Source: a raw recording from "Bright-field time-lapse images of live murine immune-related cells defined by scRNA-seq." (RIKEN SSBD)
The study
The depositors filmed single live mouse cells in bright field, then isolated each with an automated cell picker and profiled it by single-cell RNA sequencing, which gave its type. One set covers three cell lines (T cell, leukemia, hematopoietic progenitor); the other covers primary peripheral blood mononuclear cells (CD4+ T, CD8+ T and B cells).

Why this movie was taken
It is one of many single-cell recordings in the primary blood set, made to pair live images with a sequencing-defined type; it was not chosen for any event. It shows one primary CD8+ T cell. No treatment, stimulus or control is recorded; medium, temperature and substrate are unknown. Greyscale transmitted light, Nikon Ti2-E inverted microscope, 20x objective, one focal plane, no reporter: brightness is optical contrast and depends on focus. 30 frames, 1 min apart, 0 to 29 min, single panel. The field is a 32 x 32 µm crop, enlarged 4x (0.08 µm per pixel shown; original 0.32 µm), with fixed contrast and no frames dropped or averaged. The crop appears re-centred on the cell in each frame (inferred), so travel across the dish cannot be read.

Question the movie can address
What do the cell's outline, size, shape and internal texture look like over 29 min, and do they change?

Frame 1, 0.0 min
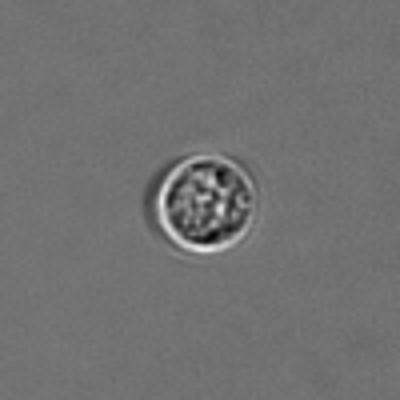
This primary mouse CD8+ T cell is sitting in a rounded, unpolarised state, the shape expected of a quiescent blood lymphocyte with no firm adhesion or directional cue. Its outline is a smooth, nearly perfect circle about 7.5-8 µm across, in the range for a small resting T cell rather than an enlarged blast. It shows no leading lamellipod, trailing uropod or bleb.

In such cells a nucleus rich in condensed chromatin fills most of the volume, leaving a thin shell of cytoplasm for mitochondria, the centrosome and a few vesicles. A contractile actomyosin cortex, with ERM proteins tying it to a microvillus-covered membrane, normally keeps the cell round. Chemokine or antigen-receptor signals can break that symmetry within minutes through Rac-driven actin assembly at one side and Rho-driven contraction at the other.

The mottled interior probably combines chromatin clumps with organelles lying above and below the nucleus, but without a label no nuclear border can be assigned. A small ring-like body against one edge may be a vesicle or organelle. The crisp, continuous margin suggests an intact cell, though one frame cannot establish viability. With no recorded stimulus, the movie asks whether this shape and texture hold or change over 29 minutes.

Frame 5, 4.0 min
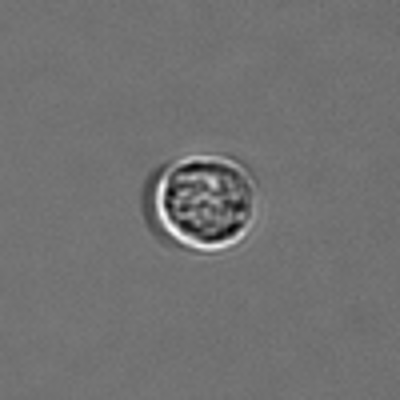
The CD8+ T cell stays rounded and unpolarised, but its interior is reorganising or turning over from one minute to the next. The outline remains smooth and about 8 µm across, with no lamellipod, uropod or bleb. By 4 min it is very slightly oval, a difference seen in only one frame, so it does not yet show symmetry breaking.

The mottled texture, by contrast, is rearranged in every frame. A compact dark body stays near one margin through 2 min. At 3 min a similar one lies deeper in the cell, and by 4 min neither is distinct; these need not be the same structure. Mitochondria and vesicles could shift within the thin cytoplasm this quickly, but a loosely attached round cell could also roll, carrying nucleus and organelles through the focal plane together. Small focus changes could add to the effect. The ring-like body noted at 0 min is not recognisable by 1 min, so its identification as a vesicle or organelle is weak.

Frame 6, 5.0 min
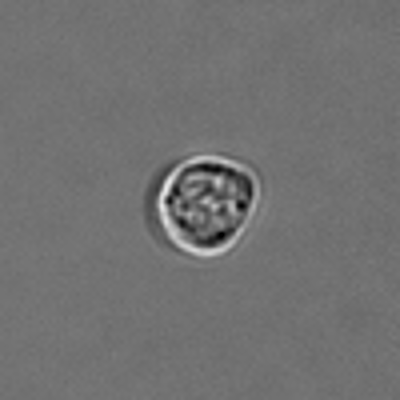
The CD8+ T cell has lost its round symmetry: within a minute one side of the cell has pushed out into a blunt corner, and the margin on both flanks has flattened. The slight ovalness at 4 min was probably not the start of this change, because it pointed lower on that side, while the stretch next to the present corner was then slightly flat. The cell is still about 8 µm across and its margin is continuous, so this is a local change of shape rather than swelling or rupture.

Probably the cortex has weakened locally or actin is assembling beneath that patch, while tension holds the rest of the surface. A thin lamellipod or a rounded, clear bleb is not resolved, and one frame cannot show lasting polarity. A tilted or rolling cell that was already uneven could give a similar profile.

Several interior features, including a dark body near the corner and the upper bright patch, keep roughly their places, which argues against a large roll in this minute.

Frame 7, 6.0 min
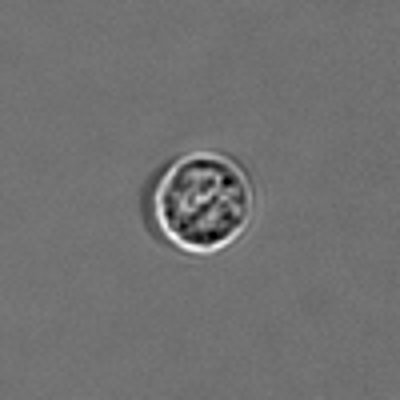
The CD8+ T cell has rounded up again: the blunt corner is gone within a minute, so the asymmetry at 5 min was transient and did not become a stable front. Both flattened flanks have curved back into a continuous, nearly circular margin about 8 µm across, with no sign of rupture or swelling.

Probably actin and myosin rebuilt the cortex beneath the bulging patch and tension pulled it in. In other cells, bleb-like protrusions retract this way in about a minute or two, and a small protrusion that finds no adhesion or sustained signal commonly collapses.

The interior has also rearranged. A dark oblique band now crosses the middle, and a compact dark body lies nearer the upper flank than the one beside the former corner, though the two need not be the same structure. Rolling, which could have turned the corner out of profile, is therefore harder to exclude for this minute than for the last.

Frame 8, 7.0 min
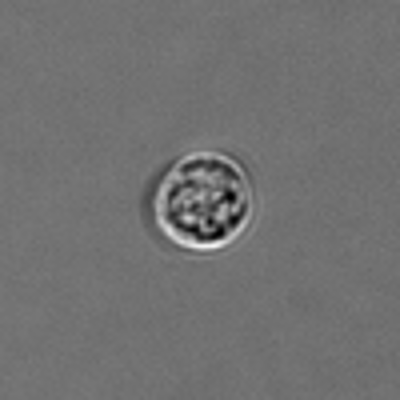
The CD8+ T cell keeps its rounded form and size for another minute, with no return of the corner, while its contents continue to rearrange. The margin stays continuous and about 8 µm across, with only a slight flattening of the upper left flank, too small to count as a new polarity.

The oblique dark band has gone. A compact dark body now lies against the right flank, about 1 µm below the one seen at 6 min. If it is the same structure, that shift is within reach of organelle transport or a partial roll of the cell. The other features do not clearly turn with it, so a simple in-plane rotation is not established.

Along the left side the pale rim has become broader and less sharp. The nucleus and organelles may have moved away from that margin, leaving clearer peripheral cytoplasm, or the membrane may be tilted there. A small focus change could also broaden the rim, so one frame does not show a protrusion starting.

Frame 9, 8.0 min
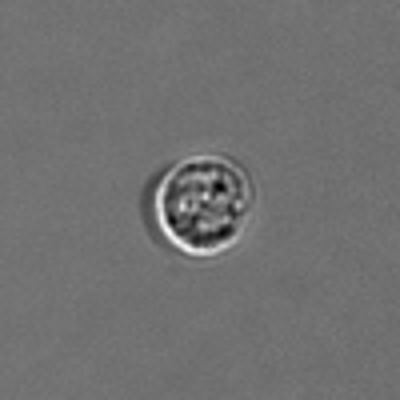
The CD8+ T cell remains round and about 8 µm across, and the broad pale rim seen at 7 min has narrowed to a crisp edge. That rim therefore did not develop into a protrusion; a brief tilt of the membrane, a shift of the contents or a focus change could each explain it.

On the opposite side, the margin is slightly uneven over a short stretch, beside a small bright spot just inside it. Its faintness alone says little about the cell, because that side has been the weakest in contrast in most frames, as uneven illumination would make it. A vesicle or organelle may lie beneath the uneven stretch. The rest of the outline is smooth and the cell has not shrunk, so there is no evidence of rupture.

The compact dark body now lies about 1.3 µm farther inward and upward, if it is the same structure. The other features do not keep a fixed pattern around it, so organelle movement and an out-of-plane roll both remain possible.

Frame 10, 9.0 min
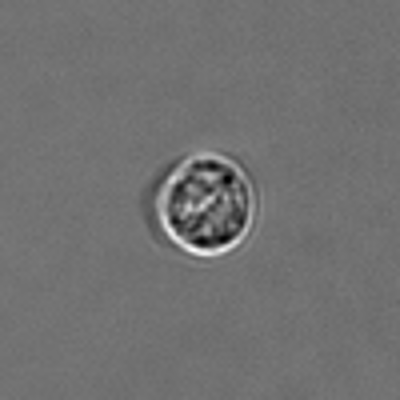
The CD8+ T cell's margin is changing locally again: the left side now bulges into a low, blunt point, with the upper left flank flattened above it. The rim there is broad and pale, as at 7 min, after being crisp at 8 min. A pale zone returning on the same side is more suggestive of a real local deformation than one frame was, perhaps cortical tension fluctuating or a little organelle-poor cytoplasm pushing outward. A tilted membrane or small focus change could still broaden the rim, and the bulge is too slight to call a lamellipod or lasting polarity.

On the opposite side, the uneven stretch of margin is smooth again and the bright spot beside it is gone, further evidence against rupture. The compact dark body, if the same one, lies about 1 µm closer to the upper right margin. Much of the interior keeps its layout without turning, although an oblique bright streak now crosses the centre, which favours internal movement over a large roll this minute. The dark patch along the bottom adds little to this, because it lies beside the brightest stretch of rim and may be edge contrast.

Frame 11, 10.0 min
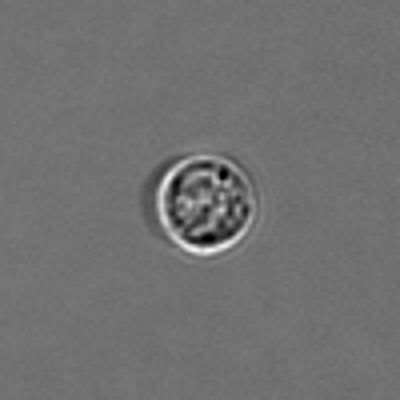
The CD8+ T cell has rounded up again: the blunt point and flattened flank seen at 9 min are gone, and that side now has a smooth, crisp rim. Like the corner at 5 min, this bulge did not last beyond one frame, so the cell has still not established a front. Cortical tension probably restored the curve, although a small tilt of the cell could also turn a slight bulge out of profile.

The opposite margin is thin again, with a slight kink, much as at 8 min. Its faintness is usual for that side, but because the left and right margins have strengthened alternately since 7 min, slight rocking of the whole cell competes with separate local events.

The interior keeps much of its layout from the minute before, turned counter-clockwise by no more than about 10°. The compact dark body, if the same one, has slid about 0.5 µm along the upper margin in that sense, so a slight turn and local movement both fit. A pale arc now follows the upper left margin inside a dark crescent; it might mark the nuclear edge or nearby organelles, but it cannot be assigned without a label.

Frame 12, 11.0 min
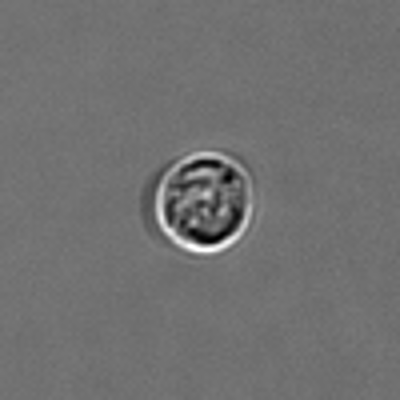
The CD8+ T cell keeps its size and still has no front, but its outline has relaxed into a very slight oval, about 7.8 by 8.2 µm, with the right flank a little straighter. That is too small a change to call polarisation; slight variation in cortical tension or a small tilt could produce it.

The right margin, faint and kinked at 10 min, is continuous again, but most of the rim has strengthened too, so a change of focus or cell height explains this better than a local repair of the edge.

Inside, the compact dark body, if the same one, has shifted about 0.6 µm along the upper right margin. The pale arc persists as a straighter band under the top margin, and the lower dark patch now extends as a crescent up the right side. The crescents run alongside the rim and have deepened with it, so they are probably largely edge contrast. The central pattern has also changed, so organelles may have redistributed or the cell rolled partly out of plane, but this minute does not separate these from refocusing.

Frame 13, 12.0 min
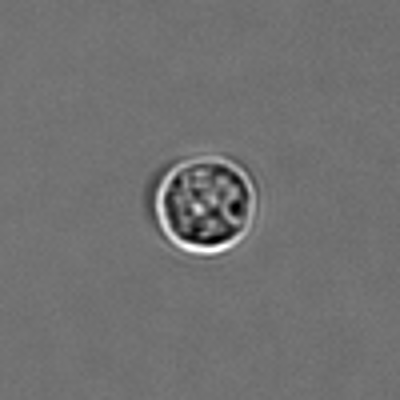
The CD8+ T cell has returned from a slight oval to a near circle about 8 µm across, with a smooth, continuous margin and the straighter right flank curved again. The oval at 11 min was therefore another brief fluctuation, as expected if cortical tension keeps restoring the round shape and no lasting signal sets up a front.

The interior has changed much more. The pale band under the top margin has broken up into separate spots, and a compact dark body now lies by the right flank with a pale arc around its inner side. If it is the body seen at 11 min, it moved about 2.4 µm, swinging clockwise by roughly 55° around the cell, which organelle transport or a turn of the cell could achieve. The rest of the interior does not clearly follow it, so a turn is not established. The arc may outline a vesicle or indentation, or simply be an optical fringe around a dense organelle.

The lower dark crescent remains beside the brightest stretch of rim, so it may partly be edge contrast and says little about rotation.

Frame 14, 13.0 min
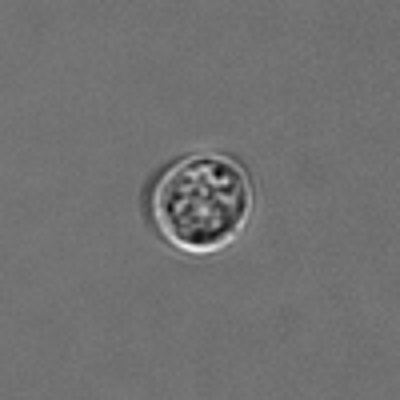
The CD8+ T cell still has no front, but its near-circular outline has slackened again: the upper left and lower right flanks are slightly flattened, while overall size stays near 8 µm. As at 11 min, uneven cortical tension or a small tilt would be enough. At lower right the rim is briefly interrupted by a small notch, possibly a local fold or dent in the surface; with no swelling or spilled contents, it is not evidence of rupture.

A compact dark body now lies by the upper right margin, with a pale patch on its inner side, much like the pairing at the right flank a minute ago. If it is the same body, it moved about 3 µm, back toward its 11 min position, a counter-clockwise swing of nearly 70°. A pale border recurring with it favours a fringe around a dense organelle over a separate vesicle. A dark spot at the left margin could have shifted in the same sense, and the rest of the interior fits best at about the same angle, though no more closely than unrelated frames can. A turn of the whole cell is therefore plausible but unproven.

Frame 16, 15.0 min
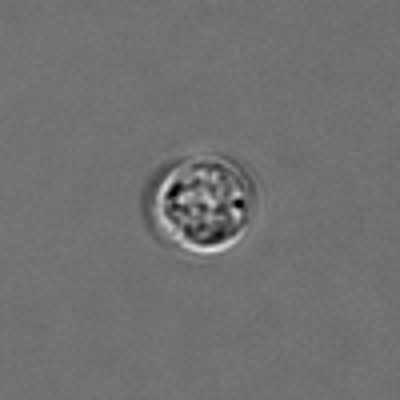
The CD8+ T cell has probably turned clockwise in these two minutes, while it stays round, about 8 µm across and without a front. The compact dark body, if the same one, follows the right margin downward by about 1.6 and then 1.2 µm, still with pale patches beside it, while the left dark spot rises and becomes more distinct. The finer pattern turns in the same sense, by roughly 25° in the first minute and 20° in the second, when the match is closest. A weakly attached cell could swivel this way. The lower dark patch does not follow, but beside the brightest stretch of rim it may be edge contrast rather than a structure. Some organelle movement within the cytoplasm remains likely, because the pattern is not carried round exactly.

The lower right notch is gone by 14 min, so it was a brief surface dent or optical effect. A straightened right flank then relaxes, and by 15 min the lower left flank is flattened and slightly kinked. The rim has weakened around most of the cell by then, most of all on the right, where a thin double contour lies above. A change in focus or cell height, perhaps with a tilt, could do this; size is unchanged, so rupture is unlikely.

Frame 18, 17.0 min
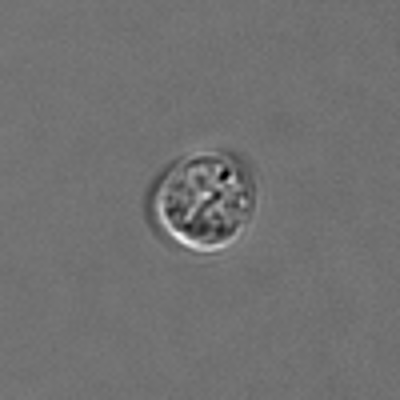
The CD8+ T cell's surface is still fluctuating without forming a lasting front. At 16 min the left side bulges slightly beneath a broad pale rim, above a kinked lower left flank. By 17 min the rim has narrowed and the kink has smoothed, leaving the upper left flank flattened. The cell remains about 8 µm across, so uneven cortical tension or a slight tilt remains sufficient.

The contents lose the arrangement they had at 15 min. At 16 min two compact dark bodies lie at upper right and lower right, each about 2 µm from the single body at 15 min; either could be its successor, so the body can no longer be followed with confidence. The upper one persists, shifting about 0.7 µm toward the margin by 17 min, while the lower one and the former left spot are no longer distinct. The rim stays weaker than before 15 min, so part of this turnover may come from a different focal level through the cell.

An oblique dark streak with a parallel pale one now crosses the middle. It could be an elongated mitochondrion or a nuclear fold, but rolling or refocusing could also have brought it into view.

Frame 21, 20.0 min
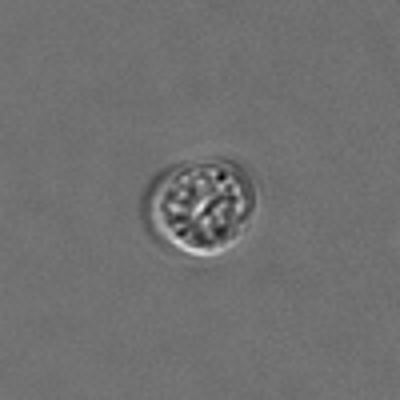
The CD8+ T cell still has no lasting front, but its contents are holding a steadier arrangement than before. A compact dark body stays near the upper right margin throughout, shifting no more than about 0.5 µm relative to the cell. The oblique paired streak through the centre shortens and curves by 18-19 min, then at 20 min is long again, in nearly the same place and direction. Much of the finer pattern also persists from minute to minute, which argues against a large roll.

This steadiness comes while the faint background slides past the cell by about 3.5-4.6 µm each minute, faster than in most earlier minutes. If that background is fixed, the cell is drifting, and rolling along a surface would turn a cell this size by 50-65° a minute. It is therefore probably sliding or floating without rolling. Its rim is faint throughout, as if it sits at a different height.

The body is probably a dense organelle held in the cytoplasm, while smaller contents shift around it: a pale hook beneath it at 18 min breaks into spots by 19 min. The cortex keeps fluctuating, from nearly circular at 18 min to slightly wider than tall at 20 min, about 8.2 by 7.6 µm with a flattened top. Uneven cortical tension could produce this, but the faint edge makes it uncertain.

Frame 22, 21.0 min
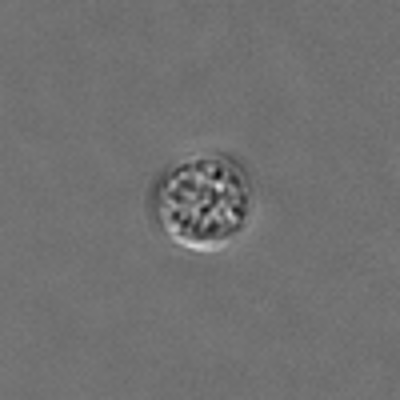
The CD8+ T cell looks narrower than a minute ago, about 7.2 µm wide and 7.8 µm tall, so the widening at 20 min was brief and gave no lasting axis. A real contraction is doubtful, however: its rim is the faintest so far on almost every side, as a change in cell height or focus would make it. The flattened top and lower right kink are no longer seen. If the outline did change, cortical tension has probably redistributed, and a small tilt could also narrow the profile.

At the bottom, a broad pale cap about 1 µm deep now lies below the mottled contents, ending abruptly at lower right. It could be organelle-poor cytoplasm pushed out in a shallow bleb. A tilted membrane or focus change could equally thicken this already bright rim, so one frame does not establish a protrusion.

The compact dark body shifts only about 0.3 µm relative to the cell, and much of the pattern around it also holds without turning, while the background slides past by about 6 µm, the fastest step so far. This again fits a cell drifting without rolling. The central streak has broken up, leaving a short dark spot near its former middle; if it is one structure, it has bent or partly left focus.

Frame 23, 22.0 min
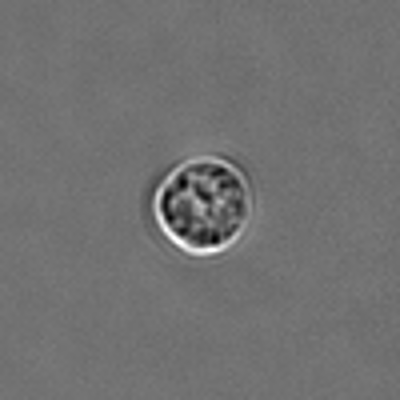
The CD8+ T cell is nearly round again, about 7.8 by 8.1 µm, and the pale cap at its lower edge has given way to a narrow rim continuous around the whole cell. The cap therefore did not grow into a protrusion. If it was a shallow bleb, it retracted within a minute, but the rim sharpened on every side and the internal texture coarsened together, which points to a change in focus or cell height. The return to a larger profile therefore needs no swelling.

The left side keeps a low, blunt corner between slightly flattened flanks, probably uneven cortical tension, as in earlier brief bulges.

The compact dark body at upper right is no longer distinct, although a broader dark patch lies near its former place. Separate dark bodies now lie at upper left and along the bottom, with a short oblique streak above the centre. With the focal plane in doubt, these may be different organelles coming into view, and the steadier arrangement of 17-21 min cannot be followed further.

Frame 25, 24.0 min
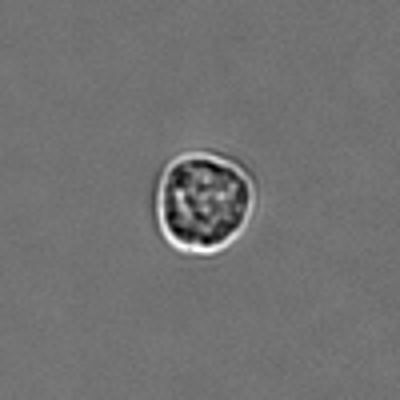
The CD8+ T cell first rounds up, then deforms on several sides at once, its clearest departure from a circle since the corner at 5 min. By 23 min the left corner has gone, so it too was brief, although a faint, doubled upper left margin leaves that edge uncertain. By 24 min the left and lower right flanks are flattened and the upper right flank is almost dented, leaving a blunt corner on the right.

The cell still spans about 8 µm and its rim is well defined almost all round, so a focus change alone cannot explain this outline. Probably cortical tension has become uneven, pulling some stretches flat while others bulge. A tilted cell that was already uneven remains possible, and one frame does not establish a front. A tiny notch in the lower rim may be a surface fold.

The contents largely keep their layout into 23 min, perhaps turned slightly, but by 24 min it is lost along with the round outline. A dark body by the lower margin shifts only about 0.5 µm per minute or less, but edge contrast may hold it there, so it says little about rolling. Organelles may have been rearranged as the cell deformed, or the cell may have rolled.

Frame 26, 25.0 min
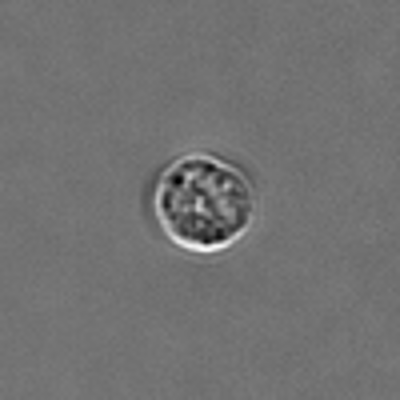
The CD8+ T cell stays about as uneven as a minute ago, but the pattern of unevenness has changed: the left and lower right flanks have curved back out, while the dent on the upper right flank persists and deepens slightly, to about 0.3 µm below a circle. Most earlier bends and bulges were gone within a minute, so a dent in the same place in two successive frames is better evidence of a real local deformation, probably uneven cortical tension. It still gives no front. The rim on the right is now so faint that the fate of the blunt corner there is uncertain. The cell spans about 7.8 µm, and the tiny lower notch is gone.

Dark bodies at upper left, beneath the dent and at the lower margin lie close to dark patches in the previous frame, and the upper left one has become more compact. The finer pattern, however, resembles that frame no more than unrelated ones, with or without a turn, and dark patches beside the rim may be edge contrast. The landmarks therefore do not exclude a roll. Organelle movement and the generally weaker rim, which suggests a focus shift, could also explain the change.

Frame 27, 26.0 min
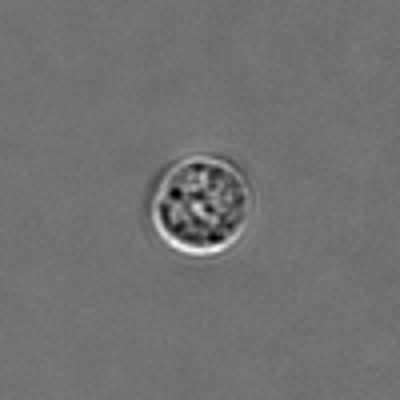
The CD8+ T cell has probably turned slightly as a whole while its surface keeps fluctuating. The compact dark body at upper left and the dark patch under the top margin have shifted about 0.7 and 0.6 µm relative to the cell, both counter-clockwise by roughly 10-15°. The left-edge patch and the pale central streak change in the same sense. The lower dark body either stayed put or is its neighbour moved along the margin, so a rigid turn is not proven. Organelles sliding within the cytoplasm could contribute, and a new dark spot beside the streak shows that local rearrangement or refocusing continues.

The upper right dent has nearly smoothed out, so it lasted about two frames. A new flattening, slightly indented, lies on the upper left flank next to the compact dark body, probably from uneven cortical tension. A 10-15° turn could not carry the old dent that far. The cell still spans about 7.8-8 µm and has no front.

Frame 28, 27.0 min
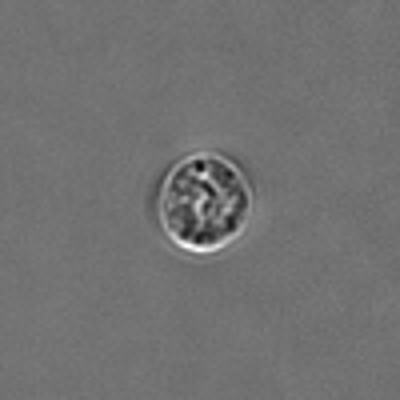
The CD8+ T cell may have turned substantially this minute, in the opposite sense to the last. The compact body at upper left and the dark patch under the top margin could have moved clockwise by about 45-55° to become the two upper dark bodies. The central pale streak, with a dark spot beside it, becomes nearly vertical as such a turn would predict. The lower dark body fits less well, at about 30°. A top patch that simply condensed or came into focus is also possible, with the left body lost from the plane. A turn that reverses within minutes would suit a weakly attached cell rocking or rolling, but a rigid rotation is not proven.

The upper left indentation has gone, so it too was brief. The cell is now slightly oval, about 7.5 by 8.2 µm, with a flattened lower right flank. Uneven cortical tension or tilt could account for this; there is still no front.

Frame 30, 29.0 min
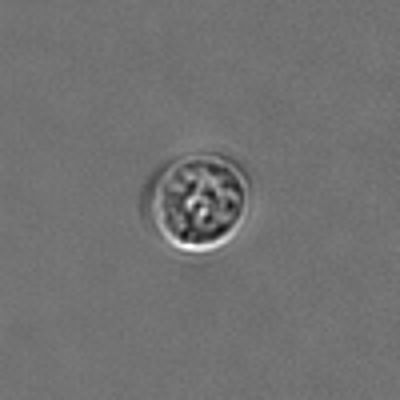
The CD8+ T cell ends the recording as it began: rounded, about 7.5-8 µm across and without a front. At 28 min its upper left and lower right flanks are flattened, stretching it slightly between lower left and upper right. By 29 min it is nearly round again, leaving only a faint bulge on the left. Cortical tension has probably restored the shape once more, though the faint upper left rim at 28 min allows for a tilt.

The contents look finer-grained at 28 min, yet they keep much of the layout of 27 min: the pale central streak and the dark marks beside it remain, turned by less than 10°, although the compact upper body is gone. Any turning before 27 min had therefore nearly stopped, and the finer grain may come from the weaker focus. By 29 min the centre has regrouped into a pale whorl, with a dark lower right crescent that may partly be edge contrast. Small turns in either direction fit that last step about equally well, so its sense is open.

Over 29 minutes, the movie shows a changeable surface and interior but no growth, division, rupture or lasting polarity, compatible with a resting lymphocyte; shape alone cannot establish that state.

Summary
This primary CD8+ T cell stayed rounded and unpolarised for 29 minutes. In such cells, a tense actomyosin cortex normally keeps the surface round, while a large nucleus confines organelles to a thin shell of cytoplasm. Here, small departures from roundness kept appearing and fading. A blunt corner at 5 min was gone by 6 min and a low left bulge at 9 min by 10 min. Several flanks flattened at 24 min, and an upper right dent deepened slightly at 25 min before it smoothed out at 26 min. Uneven cortical tension that then evens out probably explains these changes, although tilting of the cell could contribute. In most minutes the interior lost its previous pattern almost completely, but it held together at 8-10, 17-21 and 27-28 min, and it probably turned clockwise by about 20° from 14 to 15 min. The faint background slid past the cell by roughly 0.5-6 µm a minute, so the cell was probably drifting and only weakly attached. It ended about as large as it began, without division, rupture or a lasting front.

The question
The movie answers this partly. It is clear about overall shape and size: the outline is near-circular and about 7.5-8 µm across at 0, 8, 13, 22 and 29 min, with no lasting growth or shrinkage. Brief changes of shape also occur, best seen at 5 min and 24-25 min. The lower width at 21 min, about 7.2 µm, is doubtful because the rim was then the faintest of the movie. The internal texture is mottled throughout and its pattern changes. One-minute sampling does not force such turnover: another CD8+ T cell of the dataset, spread out and staying put, kept its pattern from minute to minute. Organelle movement, rolling and changes in focus or cell height still cannot be separated here in one unlabelled plane. Nor can shape alone establish a resting state.

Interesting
1. The surface deforms repeatedly, usually for one frame, without building a front. This could reflect local fluctuations in cortical tension or small blebs that retract, which in other cells takes about 1-2 min [PMC4632591]. Confidence is moderate that some deformations are real, especially the 24-25 min dent, but low on mechanism. Imaging F-actin and membrane every few seconds, with and without myosin inhibition, would test it.

2. The contents held a steadier layout at 17-21 min, just when the background slid past fastest, at 3.5-6 µm a minute. Rolling along a surface would have turned a cell this size by 50-90° a minute, so it was probably sliding or floating, perhaps at a different height, since its rim was faint. Confidence is moderate that the layout held and low to moderate on the cause, because the background pattern is assumed to be fixed. Labelled mitochondria and nucleus, followed in three dimensions with the dish position recorded, would test this.

3. The cell may swivel at times. The best case is 14-15 min, when a dark body, a spot on the opposite side and the finer pattern all turned clockwise by roughly 15-25°. A turn of about 15° the other way at 26 min is weaker, and larger turns at 13 and 27 min rest mainly on a few landmarks. Confidence is moderate for 14-15 min and low for the rest. Surface-bound beads with a nuclear label would show whether surface and contents turn together, and comparing adhesive with non-adhesive substrates would test the role of attachment.

